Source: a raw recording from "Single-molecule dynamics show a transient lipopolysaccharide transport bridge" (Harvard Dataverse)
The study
The authors follow single dye-labelled subunits (LptA, B, C, D or E) of the machine that carries lipopolysaccharide (LPS) from the inner to the outer membrane of bacteria (inferred to be live Escherichia coli).

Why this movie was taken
It is one of many recordings comparing labelled subunits and conditions, with controls. Here LptC, the inner-membrane-anchored subunit, is labelled (yellow to white; tag and dye unknown), in cells with arabinose-inducible extra wild-type LptC, induced according to the file name (concentration unknown). Uninduced recordings are the control. Blue shows cell bodies from one inverted phase-contrast still taken about 25 s earlier and repeated in every frame; it cannot show change and may be offset. TIRF lights only the cell side next to the coverslip. 150 frames, 0.10 s apart, 0 to 15.2 s, from the start of a 51 s recording; 30.7 µm square crop, 0.080 µm per pixel. No stimulus is recorded. Smoothed, static background subtracted, fixed contrast, no bleach or drift correction; brightness and spot counts are not comparable between movies. Spots may vanish by bleaching, blinking or leaving the lit zone; some may be dye on the glass.

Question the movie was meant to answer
How do single labelled LptC molecules behave, moving or staying in place, when extra wild-type LptC is induced?

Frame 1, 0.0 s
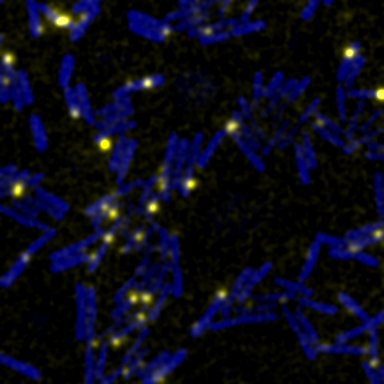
Gram-negative bacteria such as these rods must carry LPS from the inner membrane, where it is made, to the cell surface. Other work shows that the ATPase LptB, with LptF and LptG, extracts LPS and passes it to LptC, which is anchored in the inner membrane by a single helix. LPS then moves along a periplasmic bridge of LptA to LptD and LptE in the outer membrane. An LptC held in a complete bridge should be nearly immobile, because it is tied to slow-moving outer-membrane proteins, whereas LptC outside a bridge should drift within the inner membrane. Induced extra LptC, presumably unlabelled, might compete for sites on LptB, F and G and leave more labelled copies free to move; that is the idea being tested, not yet a result.

At the start, labelled LptC is sparse: many cells show no distinct spot and others one or a few. Most spots are compact, as expected for molecules that move little during one exposure, while fainter haze over some cells could be fast-moving or out-of-focus LptC. The brightest spots may contain several dyes, and those at or just beyond cell edges could be dye on glass or cell-image offset. Mobility itself cannot be judged from one frame.

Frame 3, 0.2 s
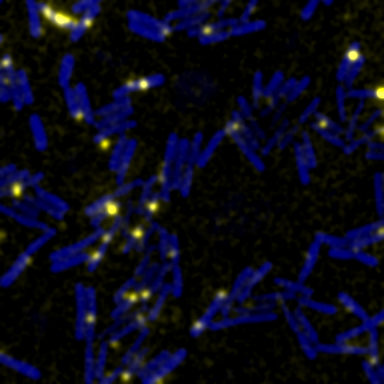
Labelled LptC already appears to behave in at least two ways. Some copies shift by roughly 0.3–0.4 µm within 0.2 s, including one that slides along its rod's long axis and another at a cell end. Steps that size are plausible for a single-helix protein diffusing in the inner membrane without a tether to the outer membrane, though two steps cannot give a diffusion coefficient. Other spots hold position to within about 0.1 µm, as LptC in a bridge would, but so would a slow-moving copy or dye on glass; the dimming stationary spot just off one cell's end is especially ambiguous.

In the crowded central cluster, two neighbouring spots become one brighter spot, probably because molecules came within the optical resolution limit; this does not show binding. One spot at a cell end fades by 0.1 s and is gone by 0.2 s, through bleaching, blinking or leaving the lit membrane. Without uninduced cells, none of this mobility can be attributed to extra LptC.

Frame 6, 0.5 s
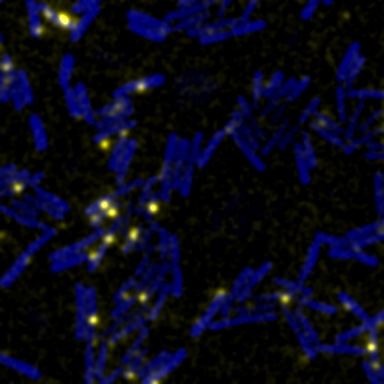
LptC continues to show both mobile and confined behaviour. In the central cluster, the single bright spot resolves into two: a shoulder is visible by 0.3 s, and the peaks are about 0.8 µm apart by 0.5 s. At least one molecule must therefore have moved, which supports the earlier reading of a chance overlap rather than stable binding. A nearby copy elongates and shifts about 0.3 µm, as expected if it moved during the exposure, though two overlapping molecules would look similar. Another spot beside it stays within about 0.1 µm, compatible with bridge anchoring or slow drift.

Two of the brightest spots, at the edge of the field and in a small group nearby, vanish between successive frames, by 0.5 s and 0.4 s respectively. Abrupt loss favours a single dye bleaching or blinking, so the earlier suggestion of several dyes is weaker for these two. Elsewhere, one spot brightens where several rods meet and then holds position; LptC probably slowed there, entered the lit membrane or recovered from a dark state.

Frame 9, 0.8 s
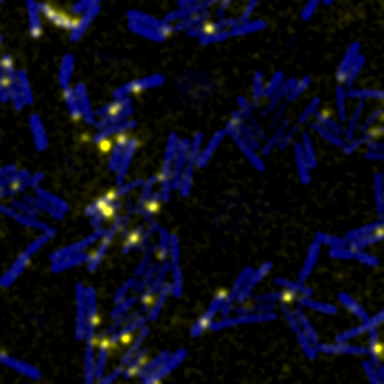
LptC keeps mixing slow and confined behaviour, and losing a spot need not mean that the molecule moved. In the central cluster, a copy below the close pair holds position to within about 0.1 µm through 0.7 s, then is gone at 0.8 s, most simply because its dye bleached or blinked in place. The pair itself blurs together at 0.7 s and partly resolves again at 0.8 s, about 0.7 µm apart, so repeated approach without lasting fusion fits chance encounters in the membrane. The nearby elongated signal shows two spots at 0.6 and 0.7 s, which favours two molecules over the motion blur suggested earlier.

Elsewhere, one copy shifts about 0.5 µm over 0.3 s in small steps, slow membrane drift rather than firm anchoring. One rod loses its bright spot by 0.7 s, leaving signal along much of its length, probably several LptC copies, some mobile. The off-cell spot brightens without moving, so dye on glass remains possible.

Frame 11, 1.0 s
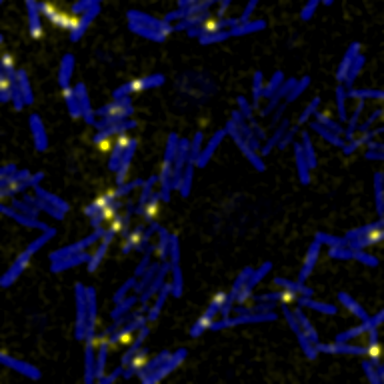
LptC shows contrasting mobility within what looks like a single rod: one copy drifts about 0.4 µm toward its neighbour along the long axis, in two similar steps, while that neighbour stays within about 0.1 µm. Stage movement or a whole-cell shift cannot explain this difference, so it probably reflects an untethered copy beside a confined one, though 0.2 s cannot prove bridge anchoring. Another copy, near the field edge, moves about 0.5 µm, again along its rod.

In the central cluster, the close pair separates from about 0.7 to 1.1 µm, further evidence against stable binding. Below it, LptC becomes visible at 0.9 s and brightens by 1.0 s, about 1 µm from where a copy vanished at 0.8 s. That gap is too wide for a dye blinking in place, so this is probably a different molecule, or the same one after moving while dark or blurred; bleaching of the lost copy stays possible.

Two spots among the lower cells disappear, one abruptly and one dimming first, through bleaching, blinking or leaving the lit membrane. Nearby, diffuse double signal becomes one compact spot, from slowing or overlap.

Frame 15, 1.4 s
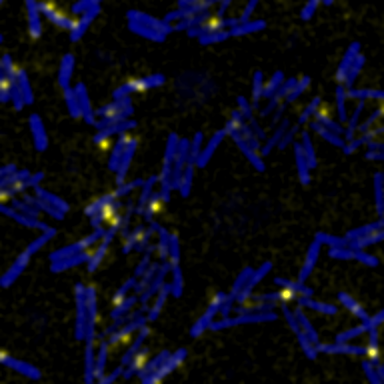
LptC in the central cluster shows that close approach is reversible: the close pair stays about 1 µm apart through 1.2 s, merges by 1.3 s and partly resolves again by 1.4 s, about 0.5 µm apart. The simplest reading is that the upper copy moved toward the lower one within the inner membrane, and chance encounter still fits better than binding. A neighbouring copy jumps about 0.4 µm by 1.1 s and then stays within roughly 0.2 µm, perhaps briefly captured by a partner, though free diffusion can also pause by chance.

The spot where several rods meet keeps its place to within about 0.2 µm, as a bridge-bound copy would. But the off-cell spot is equally still, and another appears between cells and fades by 1.4 s, probably dye on glass, so immobility alone cannot identify bridges.

Near the field edge, one bright copy dims sharply by 1.1 s without visible travel, favouring bleaching or blinking. The rod's two-copy signal also fades, ending that comparison.

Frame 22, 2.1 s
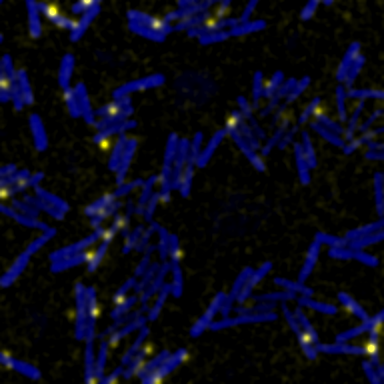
LptC shows slow dispersal in the central cluster alongside a possible switch from moving to held. The close pair merges again by 1.5–1.6 s, and the combined spot shifts about 0.4 µm by 1.8 s and then dims, so this time loss of dye, rather than separation, probably ended the overlap. The copy just below drifts away by about 0.5 µm in small steps, as untethered LptC could, while one between two nearby rods stays within about 0.2 µm.

Near the field edge, streaky signal along one rod becomes a compact spot by 1.8 s and then holds within about 0.1 µm. A mobile copy may have been captured by a partner, but overlapping molecules could look the same.

LptC where several rods meet fades in place by 1.8 s, favouring bleaching and ending that bridge candidate's track. Another copy among the lower rods nearly disappears at 1.8 s and returns within about 0.2 µm, suggesting that a confined LptC blinked. Track length therefore underestimates how long LptC stays put.

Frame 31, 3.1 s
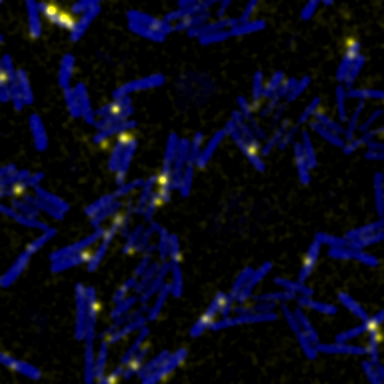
LptC includes a slow class that stays put for a large part of a second. In the central cluster, the copy between two nearby rods remains within about 0.2 µm until 2.8 s, then drifts to about 0.4 µm from its start. Bridge anchoring or a slow inner-membrane complex could explain this. Two neighbouring spots brighten to 2.4 s with little displacement, then are faint or gone by 2.8 s. Bleaching or blinking is likelier than escape.

Along another rod, LptC at one end persists through 2.9 s, and by 3.1 s a bright spot appears about 2.7 µm away instead. That is too far for plausible membrane diffusion in under 0.2 s, so this is almost certainly a different copy. In a rod with no distinct spot at 2.1 s, two LptC spots become visible, probably copies that slowed, entered the lit membrane or recovered from a dark state.

The off-cell spot stays fixed and dims only at 3.1 s, further supporting dye on glass. Long dwell alone still cannot identify bridges.

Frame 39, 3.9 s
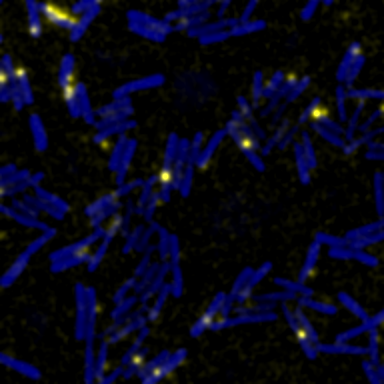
LptC that looked held can turn out to creep. In the central cluster, the slow copy beside two rods moves steadily along its rod by about 0.5 µm while dimming, so since 2.8 s it has travelled about 0.9 µm. That is too far for a copy firmly anchored to the outer membrane, and suits LptC drifting in the inner membrane, perhaps in a large complex, though a second, dimmer spot close behind it from 3.3 s makes the later positions less certain. In another rod, LptC holds until 3.4 s, dims and blurs, then is compact again about 0.7 µm along the same rod by 3.8 s. A held copy may have been released, moved and slowed again, though one copy going dark as another brightened would look similar.

In the small group, two copies end their tracks without escaping: one dims over 3.6–3.8 s, while its neighbour vanishes by 3.8 s after staying within about 0.2 µm. Bleaching or blinking is likely. The fixed off-cell spot brightens sharply before fading, so its dimness at 3.1 s was not final bleaching. Nearby, a rod without a spot at 3.2 s gains LptC by 3.4 s, and a second spot by 3.8 s, probably another copy.

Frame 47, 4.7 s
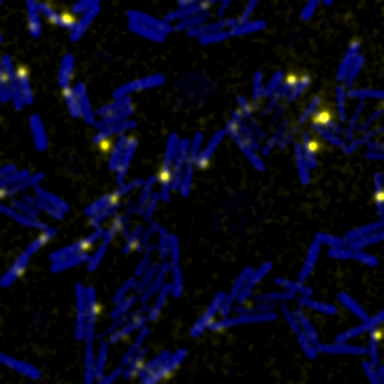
LptC tracks in this interval show how dye switching can imitate movement or escape. In the brightest close pair, beside a rod end in the loose cluster, one spot dominates at first and its neighbour about 0.6 µm away by 4.4 s, while both remain within roughly 0.4 µm of where they were. This looks like two slow copies changing brightness, rather than one copy hopping. At a rod end elsewhere, LptC nearly disappears at 4.4 s and returns within about 0.2 µm by 4.6 s, most likely a confined copy that blinked.

Some LptC still moves: one copy in the lower cells shifts about 0.5 µm along its rod by 4.2 s, pauses, then vanishes by 4.4 s. By contrast, a copy between neighbouring rod ends brightens and holds within about 0.3 µm.

A spot far from any cell stays fixed from 4.1 to 4.5 s, then disappears. This is probably dye briefly on the glass, a reminder that short-lived immobility need not mean a bridge.

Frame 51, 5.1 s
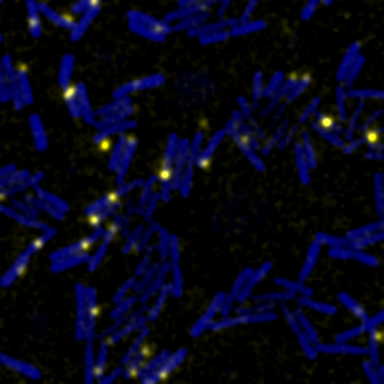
LptC shows a possible switch from mobile to held in the rods beside the loose cluster: a faint streak at 4.8 s becomes blurred signal about 1.3 µm away by 5.0 s, then a bright, compact spot in nearly the same place at 5.1 s. A copy that slowed on meeting a partner would concentrate its light this way. However, that distance is large for a membrane protein in 0.2 s, so the streak and spot may be different molecules, and one compact frame cannot show capture.

In the brightest pair, one copy fades by 5.0 s while the other drifts about 0.4 µm in small steps, supporting two slow molecules rather than one hopping. Two bright copies, one on a nearby rod and one at the field edge, hold within about 0.2 µm and then vanish between frames, at 4.9 and 5.1 s, favouring bleaching or blinking over release. Among the lower rods, another dims, recovers and dims again in place, probably a confined copy blinking.

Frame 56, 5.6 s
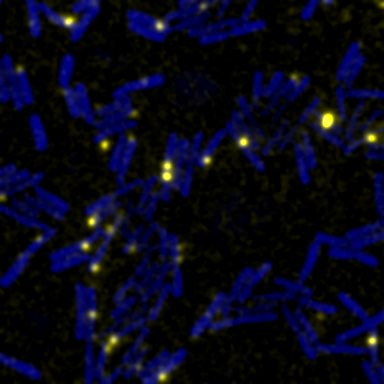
LptC in the central row of rods shows a second copy becoming visible beside a held one. Faint signal at 5.2 s brightens into a separate spot about 0.8 µm away by 5.6 s, with little travel of either. Dye recovery, or a copy slowing or entering the lit membrane, fits better than one molecule moving.

The possible capture in the rods beside the loose cluster gains some support: that copy stays within about 0.15 µm through 5.6 s, despite dimming from 5.2 s, though its arrival remains untracked. In the brightest pair, signal broadens again from 5.2 s, so the faded partner may have recovered from a dark state.

By contrast, LptC between two rod ends largely disappears at 5.2 s without visible escape, favouring bleaching or blinking. Another copy flares at a rod end at 5.4 s, shifts about 0.4 µm by 5.5 s and dims at 5.6 s, probably a mobile molecule seen only briefly.

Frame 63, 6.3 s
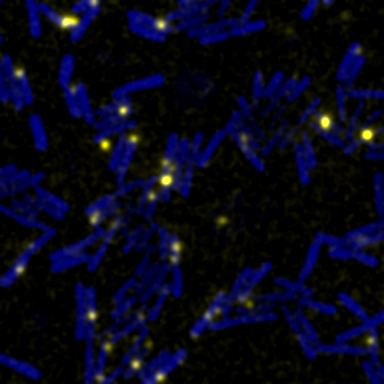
LptC in the central row of rods shows that neighbours need not stay together: the two copies sit about 0.8 µm apart until 5.8 s, then separate to about 1.3 µm by 6.1 s, as each moves slowly away from the other. Proximity without binding explains this well. The upper copy then dims sharply at 6.2 s without visible escape, favouring bleaching or blinking. In the stacked rods nearby, a copy brightens at 5.7 s and drifts about 0.8 µm along its rod by 6.2 s, slow travel that argues against firm outer-membrane anchoring. It starts close to where LptC flared and dimmed at 5.4–5.6 s, so it may be the same molecule after a brief dark state.

By contrast, a copy on a rod beside the loose cluster holds within about 0.2 µm until 6.2 s, then becomes a faint streak at 6.3 s. It may have been released and sped up, but dimming over other mobile LptC would look similar.

Far from any cell, a spot appears at 5.7 s, goes dark, and returns in the same place at 6.2 s. Probably this is dye blinking on glass, suggesting that dark gaps of several tenths of a second can interrupt real tracks too.

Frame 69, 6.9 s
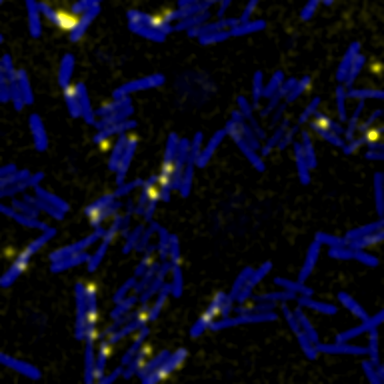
LptC wanders within small territories among the rods next to the loose cluster. The brightest copy moves about 0.5 µm from 6.4 to 6.8 s in small steps, but this brings it back to where it sat at 5.6 s, so it is roaming a region roughly half a micrometre across rather than travelling. Another bright copy nearby stays within about 0.2 µm and dims, so drift of the whole field is unlikely. A slow inner-membrane complex could roam like this; so could a confined copy, because in other work the single-helix inner-membrane protein TonB stays within about 0.27 µm radius and the outer-membrane protein FepA within about 0.18 µm [PMC5147803]. Faint streaks beside it may be faster copies.

In one lower rod, a copy holds within about 0.2 µm as two more become visible, about 1.4 and 2.3 µm away. They probably slowed, entered the lit membrane or left a dark state.

In the central cluster, brightness switches between neighbours about 1.3 µm apart at 6.9 s, but both were already visible, favouring dye fluctuation over a hop. A new off-cell spot appears at 6.5 s and flickers without moving, probably dye on glass.

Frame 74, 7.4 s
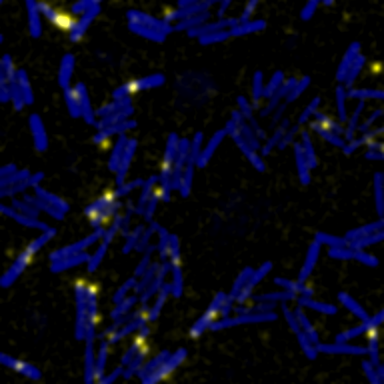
LptC in the lower rod with three copies behaves as a slow or held class: the upper and middle copies stay within about 0.2 and 0.3 µm throughout. The lowest fades in place by 7.3 s, probably by bleaching or blinking, while LptC becomes visible at the adjacent rod's end. Bridge anchoring would give such dwell, but so would a slow inner-membrane complex.

By contrast, LptC in the isolated rod to one side changes from a compact spot at 7.0 s to a streak along the long axis by 7.1–7.2 s, then concentrates again about 0.7 µm from its start. At least one mobile copy probably slowed, although a second, visible at the outset, prevents a secure track.

In the small group, one copy brightens at a rod end within about 0.3 µm while another drifts about 0.4 µm. The central cluster's lowest signal shifts about 0.5 µm, but its two-peaked shape at 7.1–7.2 s suggests overlapping copies, one of which was lost, rather than simple travel.

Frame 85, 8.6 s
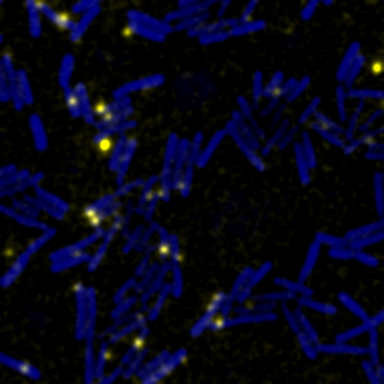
LptC shows another possible move-then-hold, this time in the isolated bent rod. Its signal advances about 1.4 µm along the long axis between 7.4 and 8.0 s, stays within about 0.2 µm until 8.4 s, then leaves diffuse signal elsewhere along the rod by 8.6 s. Free membrane diffusion followed by brief capture and release would fit, but more than one copy was present, so the track is not secure.

In the small group, the upper copy holds within about 0.2 µm through 8.0 s and vanishes by 8.2 s, favouring bleaching or blinking. Two copies below it, about 0.7 µm apart, dim at 8.4 s and return nearly in place, supporting slow molecules with fluctuating dyes.

At the paired rod ends, one copy disappears by 8.2 s as another farther down brightens; that second copy was already visible, so this was no hop. The spot just off a rod end beside the stacked rods intensifies without moving, so dye on glass remains possible.

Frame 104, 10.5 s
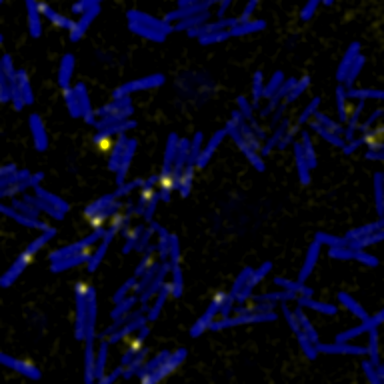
LptC in the central cluster shows held copies side by side: one stays within about 0.2 µm from 9.2 to 10.5 s, while its neighbour, about 1.5 µm away, drifts no more than 0.5 µm. In a close pair elsewhere in the same cluster, about 0.8 µm apart, one copy fades by 9.9 s and the other holds within about 0.3 µm throughout. These are two slow molecules, either bridge-anchored or in a slow inner-membrane complex.

Fewer LptC copies remain visible: spots on cells fall from about 23 per frame before 9.1 s to about 17 from 9.2 s, probably as dyes bleach.

At the field edge, LptC holds from 8.9 to 9.6 s, spreads into a streak at 9.9 s and diffuse signal at 10.2 s, then is compact near its old place at 10.5 s. Release and recapture would fit, but so would different copies passing the same site.

In the fan of rods, LptC holds until 9.6 s, appears about 0.6 µm sideways by 9.9 s and vanishes by 10.5 s. Because this shift crosses the rods' axes, a second copy in a neighbouring rod is possible. A very bright spot between nearby rods goes dark by 9.2 s and returns dimmer in exactly the same place by 10.2 s, blinking for roughly a second; it could be dye on glass.

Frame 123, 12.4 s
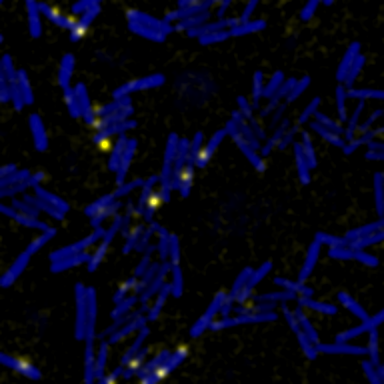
LptC in the central row of rods gives one of the clearer move-then-hold tracks so far. The copy creeps about 0.5 µm along its rod between 10.8 and 11.8 s, then stays within about 0.1 µm through 12.4 s. Capture by a bridge or slow complex would fit, although an elongated start leaves room for overlapping copies. The bright neighbour on an adjacent rod is lost by 10.8 s while this one was already faintly visible, so no molecule hopped.

In the central cluster, another copy holds within about 0.4 µm until 11.4 s and is lost by 11.8 s. A bright spot about 1.1 µm away at 12.1 s may be that copy released or a different one. The isolated bent rod shows two copies at once at 10.8 s, so its later change of position is not travel.

At the paired rod ends, one spot drifts about 0.7 µm beyond the cell outline before vanishing, making loose dye or a shifted cell possible.

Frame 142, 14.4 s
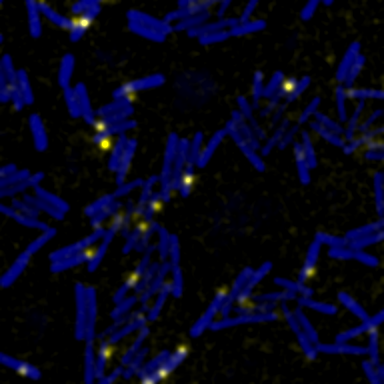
LptC in the central row shows held and drifting copies side by side. On the upper rod, one stays near the rod end until 13.9 s, then moves back along the axis, about 0.3 µm at 14.0 s and 0.5 µm by 14.3 s, while dimming, and is gone at 14.4 s. Release from a partner would fit, but so would slow diffusion, with bleaching ending the track. The copy below dims at 12.8 s and returns nearly in place, holds within about 0.1 µm from 13.5 to 14.1 s, then shifts about 0.4 µm, so its confinement may be temporary.

In the fan of rods, LptC brightens by 13.5 s and drifts about 0.4 µm by 14.4 s, slow rather than rigidly fixed.

On the paired rods, an exceptionally bright spot appears by 13.5 s, stays within about 0.1 µm, and is gone at 14.4 s. With no visible approach or escape, dye switching is likely, but this could be clustered dyes or dye on glass rather than one bridge-bound LptC.

In the central cluster, LptC dims at 13.1 s and recovers nearly in place, consistent with a confined copy blinking.

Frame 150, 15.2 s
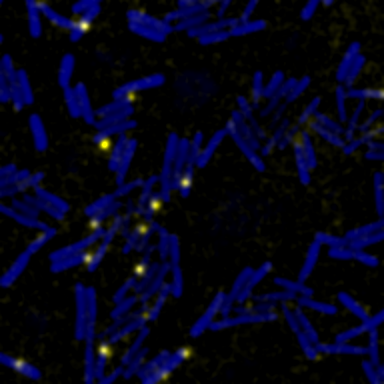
LptC at two neighbouring sites in the central cluster fades by 14.7–14.8 s and returns by 15.1 s, each within about 0.2 µm of its old place. Confined copies blinking is the simplest reading, although their nearly simultaneous gap is curious and new copies occupying the same sites would look similar. A third copy nearby flares and fades during this gap, but all three were visible at 14.5 s, so it did not hop from either site.

Lower in the cluster, LptC appears to jump about 0.9 µm and then holds within about 0.3 µm to the end. Signal at both positions at 14.7 s leaves open a move within one exposure, but two copies fit equally well. In the fan of rods, another copy dims in place and is gone by 14.8 s, favouring bleaching or blinking.

LptC thus ends the movie with slow or held copies still common despite induction and others drifting; only uninduced cells could show whether extra LptC changed that balance.

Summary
LptC, anchored in the inner membrane by one helix, takes LPS from LptB, F and G and passes it to LptA, which leads to LptD and E in the outer membrane. LptC in a complete bridge should be nearly fixed; LptC outside one should drift.

Labelled LptC showed a continuous range of motion, mostly slow. At 0.8–1.0 s, one copy moved about 0.4 µm along what looks like a single rod while its neighbour held. Other copies held within 0.2–0.3 µm for a second or more (9.2–10.5 s). Some crept (about 0.9 µm at 2.8–3.8 s), one roamed out and back over about 0.5 µm (5.6–6.8 s), and one crept and then held (10.8–12.4 s). Close pairs met and parted (0.2–1.4 s) or drifted apart (5.8–6.1 s), as unbound neighbours would. Many tracks ended without visible escape or resumed in place (14.5–15.1 s), probably through bleaching or blinking, and visible spots on cells fell by nearly half, from about 28 to about 15 per frame. One off-cell spot kept its place to within a few hundredths of a micrometre from 0.0 to 15.2 s, probably dye on glass; it shows that the field barely drifted.

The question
This movie answers the question partly. With extra LptC induced, some labelled copies move along the membrane (0.8–1.0, 2.8–3.8 and 5.7–6.2 s), while others nearly stay in place (9.2–10.5 and 11.8–12.4 s). Truly fixed copies are rare: over one second, trackable LptC on cells spreads by a median of 0.17 µm, against 0.04 µm for off-cell spots, and only 12 of 221 one-second stretches on cells spread by less than 0.08 µm. Slow LptC remains visible at 15.2 s.

The movie alone cannot show whether induction changed the balance, because it has no uninduced cells and the amount of extra LptC is unknown. Other recordings help only a little. Similarly still stretches made up 7 of 109 and 0 of 50 on cells in two other induced recordings, and 10 of 76 in one uninduced recording. The direction fits release by extra LptC, but the stretches come from few tracks and one uninduced recording with cell outlines, so chance and recording-to-recording variation are not excluded. Fast copies blur and are under-counted, blinking shortens tracks, and dye on glass mimics bridges. Fractions, dwell times and diffusion coefficients need tracking across many movies.

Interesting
First, LptC may alternate between moving and held states (10.8–12.4 s; weaker cases at 5.0–5.6 and 7.4–8.4 s). This could be capture by a bridge or by LptB, F and G. Confidence is low to moderate, because overlapping copies can look similar. Sparser labelling and tracking of an LptC mutant unable to join LptA would test it.

Second, most trackable LptC is neither fixed nor free. Its spread fits diffusion near 0.05 µm²/s, against about 0.4 µm²/s for a single-helix model protein in the same membrane [PMC4276291]. It may be riding in an inner-membrane LptB, F, G and C complex, or be confined, as TonB is [PMC5147803]. Confidence is moderate for slow motion, though tracking favours slow spots, and low for its cause. Two-colour tracking with LptB or LptF could test co-movement.

Third, on-cell spots that look held usually wander more than off-cell spots do, so stillness relative to fixed dye, rather than holding within 0.2–0.3 µm, may be the better test for a bridge. The rare fixed spots could be bridges or dye beneath cells. Confidence is moderate for the difference and low for its meaning. Two-colour imaging with LptD would help.

